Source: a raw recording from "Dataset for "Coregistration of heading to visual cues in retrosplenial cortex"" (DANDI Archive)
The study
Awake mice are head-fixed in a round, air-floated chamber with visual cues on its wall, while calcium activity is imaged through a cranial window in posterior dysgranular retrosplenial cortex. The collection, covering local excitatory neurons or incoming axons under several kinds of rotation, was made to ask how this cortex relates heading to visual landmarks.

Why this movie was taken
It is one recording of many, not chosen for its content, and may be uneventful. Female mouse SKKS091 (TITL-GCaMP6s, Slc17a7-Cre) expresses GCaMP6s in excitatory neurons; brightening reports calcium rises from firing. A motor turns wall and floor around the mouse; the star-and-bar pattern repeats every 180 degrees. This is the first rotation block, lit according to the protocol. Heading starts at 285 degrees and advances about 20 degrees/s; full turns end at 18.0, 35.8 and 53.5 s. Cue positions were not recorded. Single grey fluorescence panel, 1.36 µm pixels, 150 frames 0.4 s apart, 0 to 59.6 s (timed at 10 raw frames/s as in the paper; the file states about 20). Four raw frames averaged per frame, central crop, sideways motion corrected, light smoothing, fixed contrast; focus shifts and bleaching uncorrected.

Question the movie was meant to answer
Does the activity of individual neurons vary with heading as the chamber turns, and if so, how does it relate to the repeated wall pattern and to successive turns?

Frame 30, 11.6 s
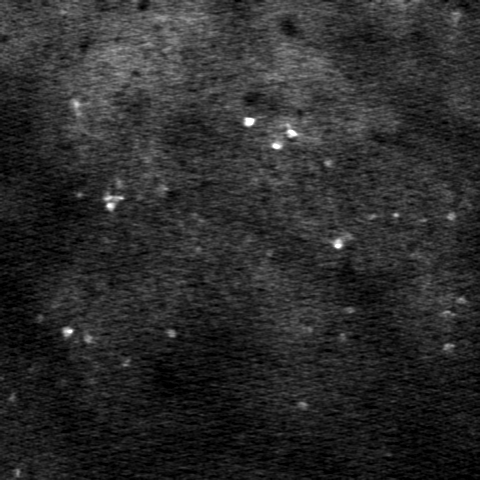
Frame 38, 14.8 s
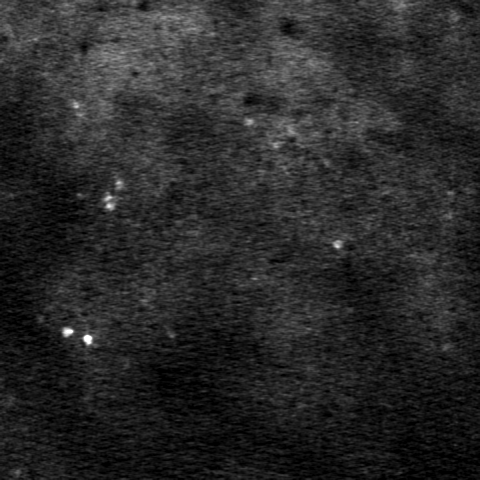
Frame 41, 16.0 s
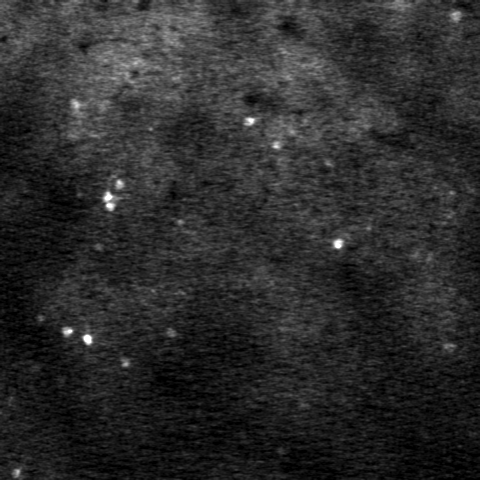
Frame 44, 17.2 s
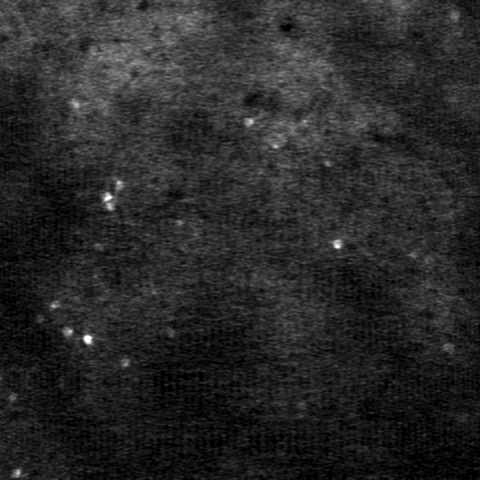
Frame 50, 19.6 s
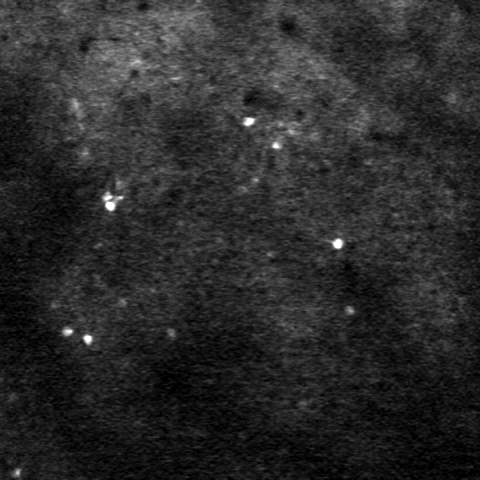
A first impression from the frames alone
Three neighbouring structures appear to light in the same order on three successive turns. Seen: the flattened spot is visible at 8.4, 27.2 and 44.0 s (headings about 94, 111 and 91 degrees). The very small spot peaks near 10, 28 and 45.6 s (near 130 degrees). The dim cell beyond it stands out at 28.8-30.4 and 46.8-49.2 s, but is doubtful at 11.6 s. The notes tracked only the very small spot. Inference: this could be a local run of elements preferring successive headings. Caveats: the flattened spot also lights at 54.4-56.0 s, near the opposite heading, the dim cell reappears at other times, and these elements were picked after viewing. A brain tilt repeating with each turn could sweep them through focus in the same order.

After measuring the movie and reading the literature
One heading-locked spot, not a three-cell sequence
In a mouse watching its surroundings turn, one tiny brain spot lit at the same facing direction on all three turns and a neighbour lit shortly after it each time, but the supposed first member of the chain came first on only two of three turns, so the three-step sequence does not hold.

The question is whether three neighbouring structures in retrosplenial cortex light in one order on each turn of the chamber. The decisive tests for meaning (darkness, reversed direction, later blocks, a depth or calcium-independent control) could not be run. The test that could be run came out against the claim: the full order holds on 2 of 3 turns.

The middle element, a very small spot, is strongly heading-locked on 3 of 3 turns. It rises at 115-116° and peaks at 131-136°, with turn correlations of 0.93-0.95 and no copy 180° away, though the wall pattern repeats there. Among 151 automatically found spots it has the highest reliability of those passing the threshold.

The cell beyond it follows on 3 of 3 turns, with half-rise lags of 1.3, 0.8 and 1.5 s. Only 2 of 150 other spots follow that tightly; with a loose criterion 20 do. The pair may therefore be two real, slightly offset cells. Yet the cell's first event is small, its peak wanders from 147 to 192°, it lights at other headings, and it was picked after viewing.

The flattened spot breaks the chain. It has no heading preference (p=0.68), and its largest event, on turn two, peaks 3.2 s after the middle spot. At the cited frames it is decaying, at baseline and slightly raised. It is dimly visible most of the time, so stills can make it seem first.

Local order is no commoner than position shuffles in 5 of 5 movies from three mice (29 of 1756 here, p=0.63). The test recovered every sequence I injected. Two other movies lie slightly above expectation, not significantly.

Focus is disfavoured but not excluded. While the small spot is on, texture across the field gains 3-5% and mean brightness 1-4%, even with active spots masked. This could be a neuropil rise or a slight focus change, and my similarity test detects blur poorly. A field-wide change of that size does not by itself explain a spot rising from near zero while the flattened spot beside it does not follow. Averaging to 0.4 s cannot create an order, but limits lag precision.

The nearest paper opened is the source, PMC10082791, which describes unimodal heading cells in this symmetric arena; the small spot fits that type, untested in darkness. I found no analysis of tissue arrangement there. What is left as new is one two-member order over three turns, whose cause is untested. I claim nothing beyond these elements in this field.

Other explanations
1. Local three-member run A-B-C. Against: full order on 2 of 3 turns; no local excess in 5 of 5 movies. For: B-C on 3 of 3. About 3%.

2. B-C as a genuine ordered neighbouring pair (two co-tuned cells, slightly offset). For: 3 of 3 turns; 1 of 5 ROIs within 60 µm follows B tightly, against 1 of 145 beyond. Against: post hoc, C active at other headings, one pair, C's peak lag varies 0.8-2.8 s. As an offset pair it may well be real; as evidence of tissue arrangement about 10%.

3. Focus sweep or tilt. Not excluded. Evidence FOR: texture near B rose 9% while B was on, on all 3 turns; part may be filter leakage from the bright spots, but with active pixels masked the gain is still 3-5% across the field, mean brightness rises 1-4%, and 3 of 5 distance rings correlate with B (shift p below 0.01). Evidence AGAINST: the change is field-wide and small while B goes from near 0 to about 1500; A and C, in the same plane, do not follow B; residual sideways shift at most 0.4 px. My earlier static-similarity test is weak: injected blur changed it by only 0.005-0.016, non-monotonically, against frame-to-frame sd 0.016. A general neuropil rise explains the same data. About 8%.

4. A, B, C as parts of one process. Against: different time courses. About 3%.

5. Landmark response to the 180° pattern. Against for B: r180 0.06; C's was -0.45.

6. Behaviour locked to the turn: not recorded here; not excluded.

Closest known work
PMC10082791 (opened) is nearest: same data; unimodal heading cells in a symmetric arena match B. What is left as new: only the B-C order in one pair, which is not established as more than two neighbouring cells with slightly different tuning.
PMC8851479 (opened, passages): head-direction cells in entorhinal cortex/parasubiculum are intermingled; different region, consistent with no local order here.
PMC4974656 (opened, passages): mouse V1 tuning similarity falls over about 38 µm; visual features, similarity rather than ordered runs.
PMC10932540 (opened, passages): RSC and thalamic head-direction cells by tetrode; no cellular map in the passages read.
PMC5557927 (abstract only): superficial RSC neurons fire in sequences during movement, place-like; no order in tissue described in the abstract.

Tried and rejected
Focus: similarity, texture amplitude, injected blur and masked distance rings. Outcome: a small field-wide brightening accompanies B, so focus is disfavoured, not excluded. I withdraw the earlier statement that static texture shows no link to B.
180° repetition of B: none.
Two overlapping structures in A (NMF): one compact component plus background.
Local order: no excess in 5 of 5 movies. Two numbers lean the other way without significance: other6 20 against 13.1 expected, other3 19 against 14.4. The main count is 29 in a check and 28 in a check (raw against display intensity).
Distance against preferred-heading difference: Spearman 0.08 main; 0.00, 0.17, -0.26, -0.16 others; near pairs few (15, 11, 0, 1, 1), so this test is weak.
I withdraw my earlier 'probably coincidental' for B-C: the follower count does not back it.
Data handling: four raw frames averaged (0.4 s) cannot make an order but blurs lags of 2-4 frames; 0.7 px smoothing cannot join spots 25 px apart; the excerpt holds just three turns, and the 150 frames were all used. Picking these elements by eye from stills could produce the impression of A first.

